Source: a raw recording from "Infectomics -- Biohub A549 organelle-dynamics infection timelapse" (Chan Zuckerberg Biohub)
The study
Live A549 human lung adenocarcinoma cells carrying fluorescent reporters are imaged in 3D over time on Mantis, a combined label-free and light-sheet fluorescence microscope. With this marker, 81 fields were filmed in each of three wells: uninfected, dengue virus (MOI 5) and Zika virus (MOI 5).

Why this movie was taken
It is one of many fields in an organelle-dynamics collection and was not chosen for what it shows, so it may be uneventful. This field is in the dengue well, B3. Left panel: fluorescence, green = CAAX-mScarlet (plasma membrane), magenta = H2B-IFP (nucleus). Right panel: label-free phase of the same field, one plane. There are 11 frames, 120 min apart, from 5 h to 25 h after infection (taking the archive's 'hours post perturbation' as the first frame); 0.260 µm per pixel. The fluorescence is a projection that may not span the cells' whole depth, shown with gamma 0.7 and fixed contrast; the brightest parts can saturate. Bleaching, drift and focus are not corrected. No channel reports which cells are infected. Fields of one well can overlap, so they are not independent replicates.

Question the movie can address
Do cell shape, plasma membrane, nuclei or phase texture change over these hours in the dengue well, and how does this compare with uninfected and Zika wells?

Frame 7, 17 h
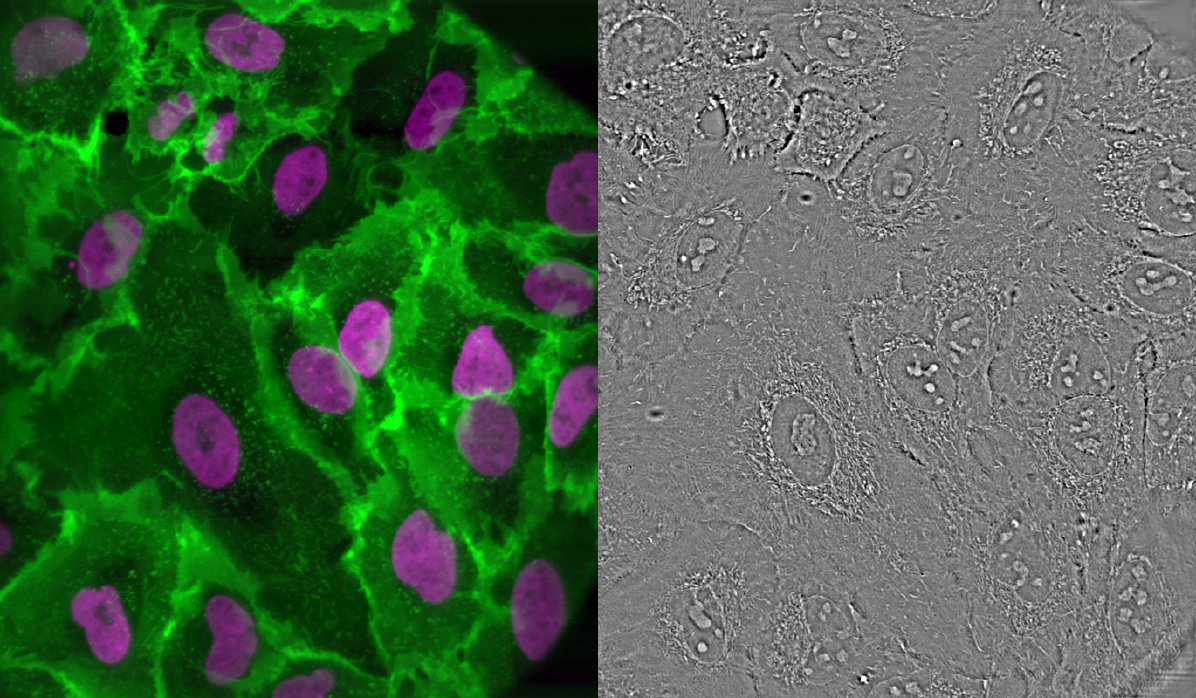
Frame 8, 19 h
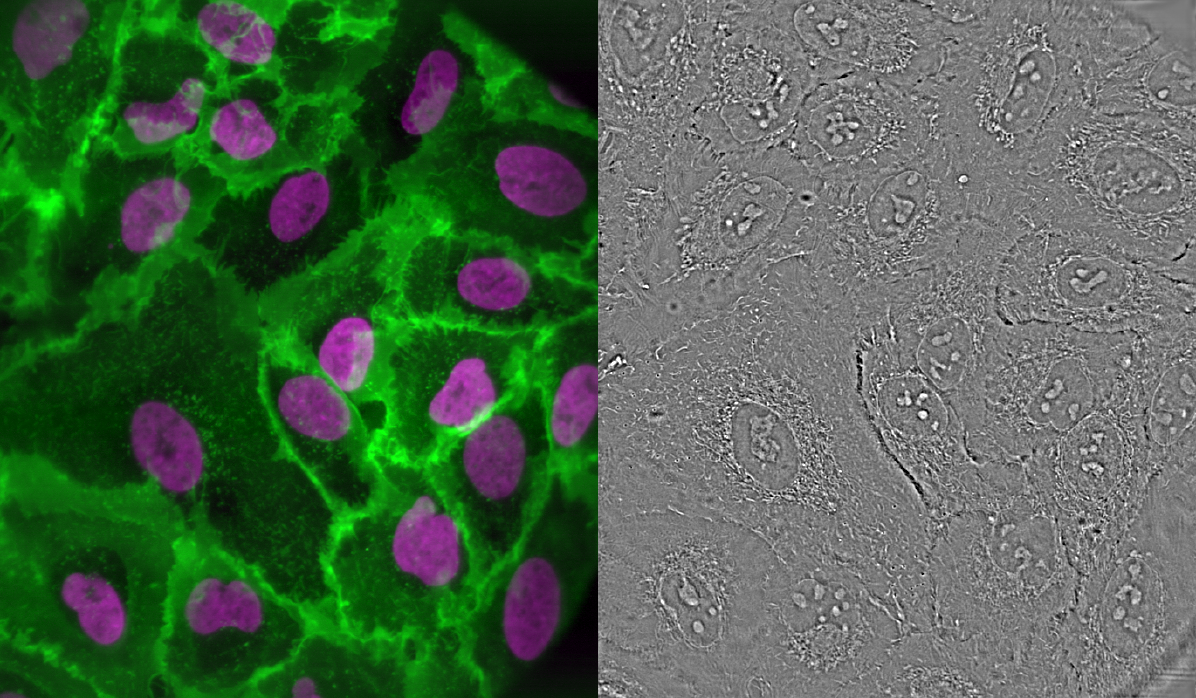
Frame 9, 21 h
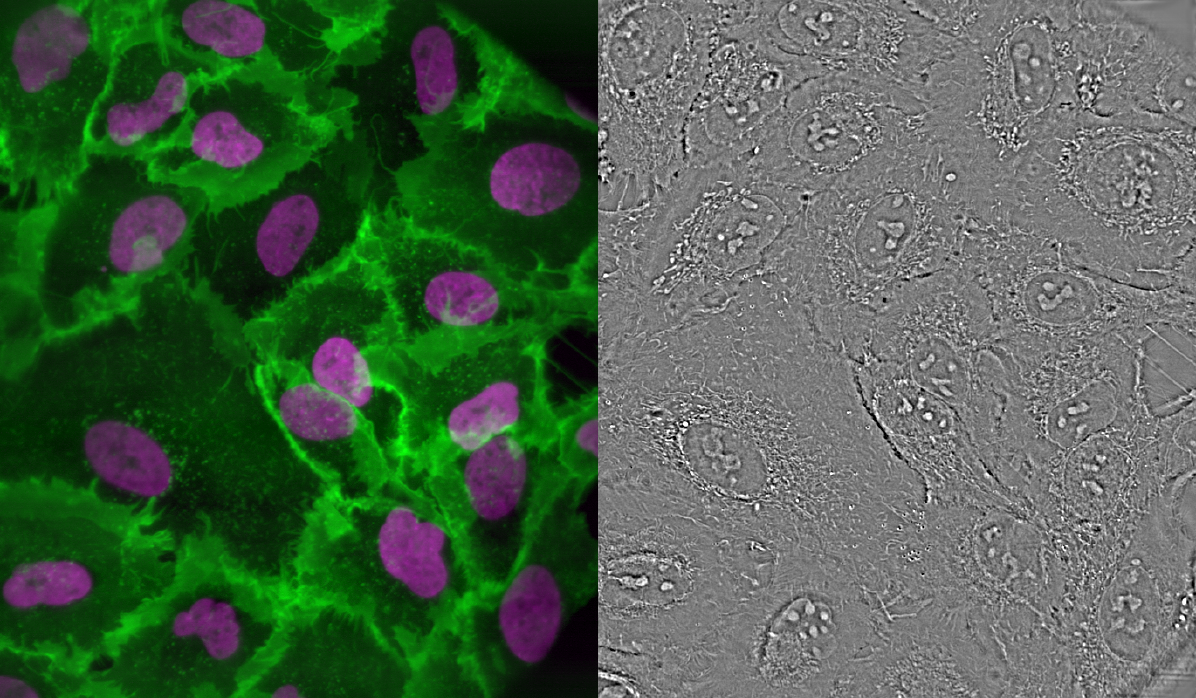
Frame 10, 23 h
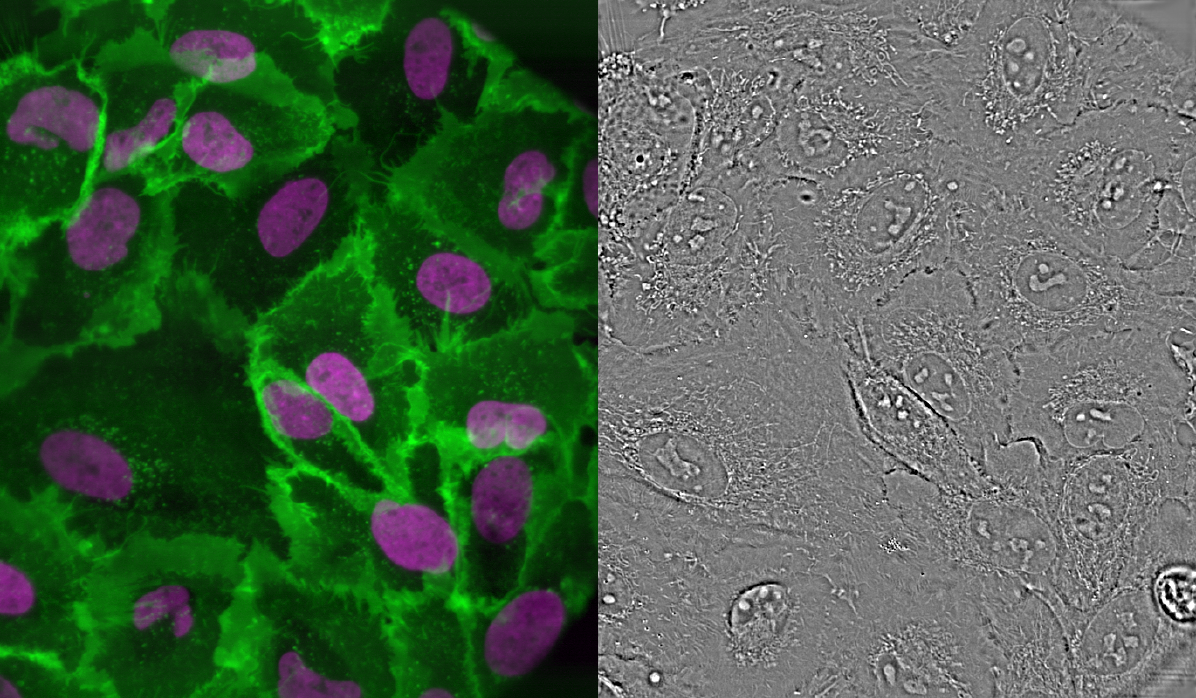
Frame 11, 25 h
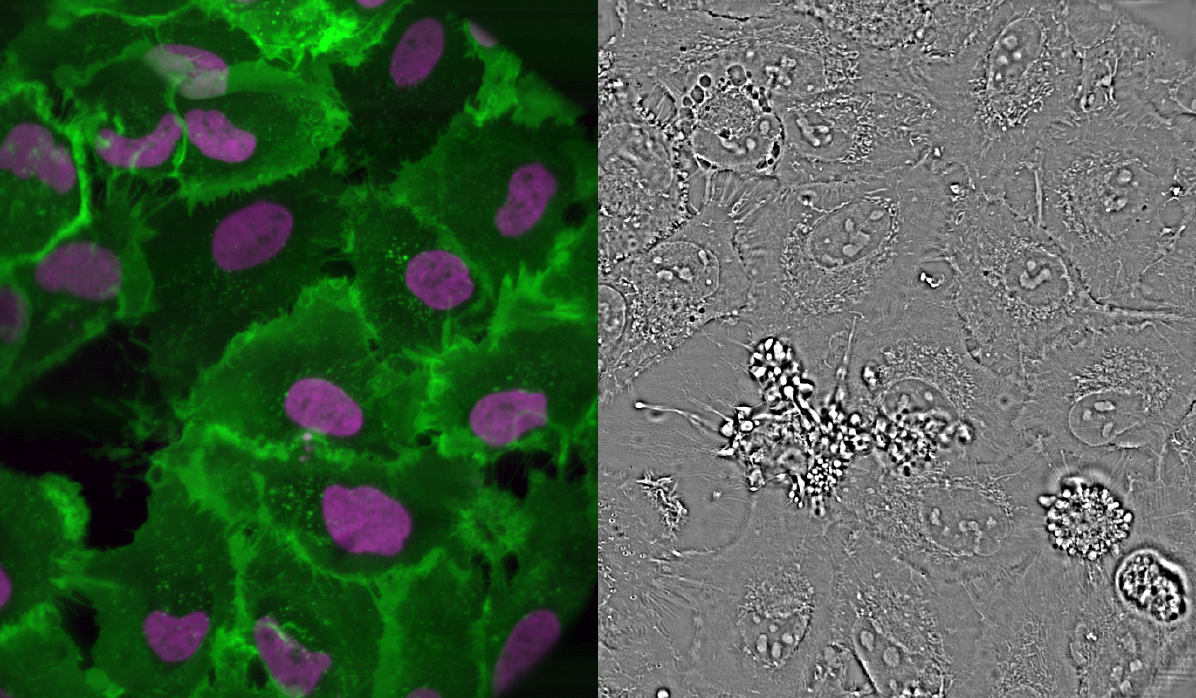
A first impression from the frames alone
A ring of large vacuoles appears within one interval in one daughter but not in its sister. Seen: at 25 h phase shows clear round vacuoles up to about 4 µm around a crescent nucleus that had hugged a compact granular cluster since 19 h. The ring is absent at 21 h and not evident at 23 h, and the sister nucleus beside it has none at 25 h. Established: flaviviruses remodel ER, and Zika can cause ER-derived vacuolation in other cells. Inference: if the two are sisters, they shared cytoplasm and probably any early viral load, so the difference suggests unequal inheritance of the granular organelles or viral compartments, later infection of one, or a stochastic stress threshold. Swollen endosomes or macropinosomes are equally possible.

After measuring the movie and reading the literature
Vacuole arc in one daughter cell, not sister
In 1 of 1 sister pair examined in the dengue well, one cell showed an arc of clear bubbles up to about 4–5 µm across around its organelle cluster in the last frame, while its sister showed none as a group in the single imaged plane; the cause is untested.

Three tests that the interpretation needs could not be run: identity of the compartment (z-stack, ER and endosome markers), infection of the cell (no channel reports it), and concordance in more sister pairs. The observation rests on 1 cell, 1 pair and 1 frame.

A cell at the upper left of this dengue-well field divided at about 17 h: one round nucleus at 15 h, two bar-shaped chromatin masses with a dark cleft between them at 17 h, a bent and a round nucleus of nearly equal area at 19 h. The sister relation holds.

By 25 h the bent daughter carries an arc of clear, bright-rimmed bodies over its granular cluster. Dark bodies of at least 1.5 µm number 3, 2, 2 and 21 at 19, 21, 23 and 25 h, of which compact 2, 2, 0 and 10. The sister has one at every time. Four fitted rim-to-rim diameters are 3.1–4.7 µm. Against a clean contrast, overlapping fixed windows showed dark area rising around both sisters, and the boxes that replaced them were hand-placed. The lower and right parts of the 'ring' are angular or slit-like and may be gaps.

The phase is one excerpted plane. It cannot have created the bodies by projection, but it could account for their sudden appearance and for the sister's lack of them. The CAAX image is a projection: no rim is evident, which is too weak to favour ER over endosomes.

The full arc was seen in 0 of 5 other movies. Smaller vacuole groups occur in 1 of 2 other dengue movies and in the one Zika movie. In 1 of 2 uninfected movies a cell held one or two round vacuoles of about 2 µm lumen. So single vacuoles are not virus-specific. My detectors did not separate the wells; the better one gave up to 8 in uninfected movies, against 7 for the arc itself.

The best account is vacuolation of one stressed cell in a field where others are dying. Infection is a plausible cause, not a shown one. Unequal inheritance has nothing here to support it beyond the contrast itself; the vacuoles appear 6–8 h after division.

The record has no paper. The nearest paper opened reports Zika-induced vacuolization in myoblasts; a review describes it in time-lapse, and dengue exposure is linked to vacuolated monocytes. The key Zika paper could not be opened. What is left as new is one sister-discordant example, which ranks as a new case of a known kind.

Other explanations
1. ER dilation as in paraptosis-like flavivirus damage. For: perinuclear, no evident CAAX rim, late. Against: one cell, no ER marker, not shown for dengue in A549 in what I read. About 35%.
2. Swollen endosomes or macropinosomes. For: round, clear or grey lumen; uninfected 006000 has similar single vacuoles, present in some frames and not others. Against: no CAAX rim evident, though projection makes this weak. About 35%.
3. Intercellular gaps or retraction. For: lower and right dark spaces are angular, lie at borders, with retraction fibres below. Against for the upper arc: round, bright-rimmed, within the CAAX-dim area. Likely for part; as the whole, about 15%.
4. Focal plane. The vacuoles were there earlier, or the sister has them at another height. For: one phase plane. Against: the bent nucleus and filaments are in view at 23 h and neighbours are sharp. About 15% for the onset; for the sister untested.
5. Unequal inheritance of viral or granular compartments. For: granular cluster beside the bent nucleus at 19 h. Against: vacuoles come 6–8 h after the telophase frame, the sister also carries perinuclear organelles, one pair. About 10%.
Rivals 1–3 concern identity, 4 timing and contrast, 5 cause, so they do not sum to one.

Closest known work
Nearest opened: PMC7508361 (passages): Zika-infected human myoblasts show strong vacuolization with ER changes, caspase-independent, 48 h. Same: flavivirus and cytoplasmic vacuoles. Differs: virus, cell type, EM, no sister pairs.
PMC6971992 (opened in passages): review citing Monel et al. 2017 for time-lapse and EM of extensive ER-derived vacuoles and paraptosis-like death with Zika. Same: vacuoles seen in time-lapse. Differs: Zika, and the passages do not report sister cells.
PMC5470047 (Monel et al.): could not be opened; known only through the two above.
PMC8121593 (opened in passages): dengue exposure raised vacuolated monocytes in whole blood at 24 h, 82.5% against 24.1% mock, linked to TNF-alpha. Same: dengue and vacuoles. Differs: blood monocytes, no virus release.
PMC11496782 (opened in passages): label-free phase imaging of Japanese encephalitis virus-infected Vero cells; the passages returned did not reach its result.
PMC9267113 (abstract only): drug-induced vacuolation in A549 without virus.
PMC12322191, PMC12706016 (abstracts only): unequal mitochondrial segregation and different sister fates, not infection.
Left as new: only a single sister-discordant example in a dengue-exposed A549 well, not found in these few searches.

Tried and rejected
Whole-field dark-blob counts rose at 23–25 h in the dengue and Zika movies opened but are dominated by blebbing and dead cells, so not used. A clustered-blob detector failed its positive control: the arc was not among its top hits. A revised one found it (7 and 6 bodies in two windows), but scored higher elsewhere: up to 11 in dengue 006005, 12 in Zika, 8 in both uninfected movies. By eye those are mostly edges, debris and blebs, with some true vacuoles at the 006005 left edge; the detector therefore does not separate the wells. Absence rests on looking, not on the detectors. The box count for uninfected 006000 gives 4–15 bodies of at least 1.5 µm and 1–3 compact; it covers more than one cell and includes border clefts. The same count scored 0 of at least 1.5 µm for the 006005 dengue cell (10 smaller) though a larger grey-lumen one is visible, so it misses such vacuoles; the Zika cell scored 6 (5 compact). Fixed windows overlapped the two sisters and were replaced, after seeing the result, by hand-placed boxes.

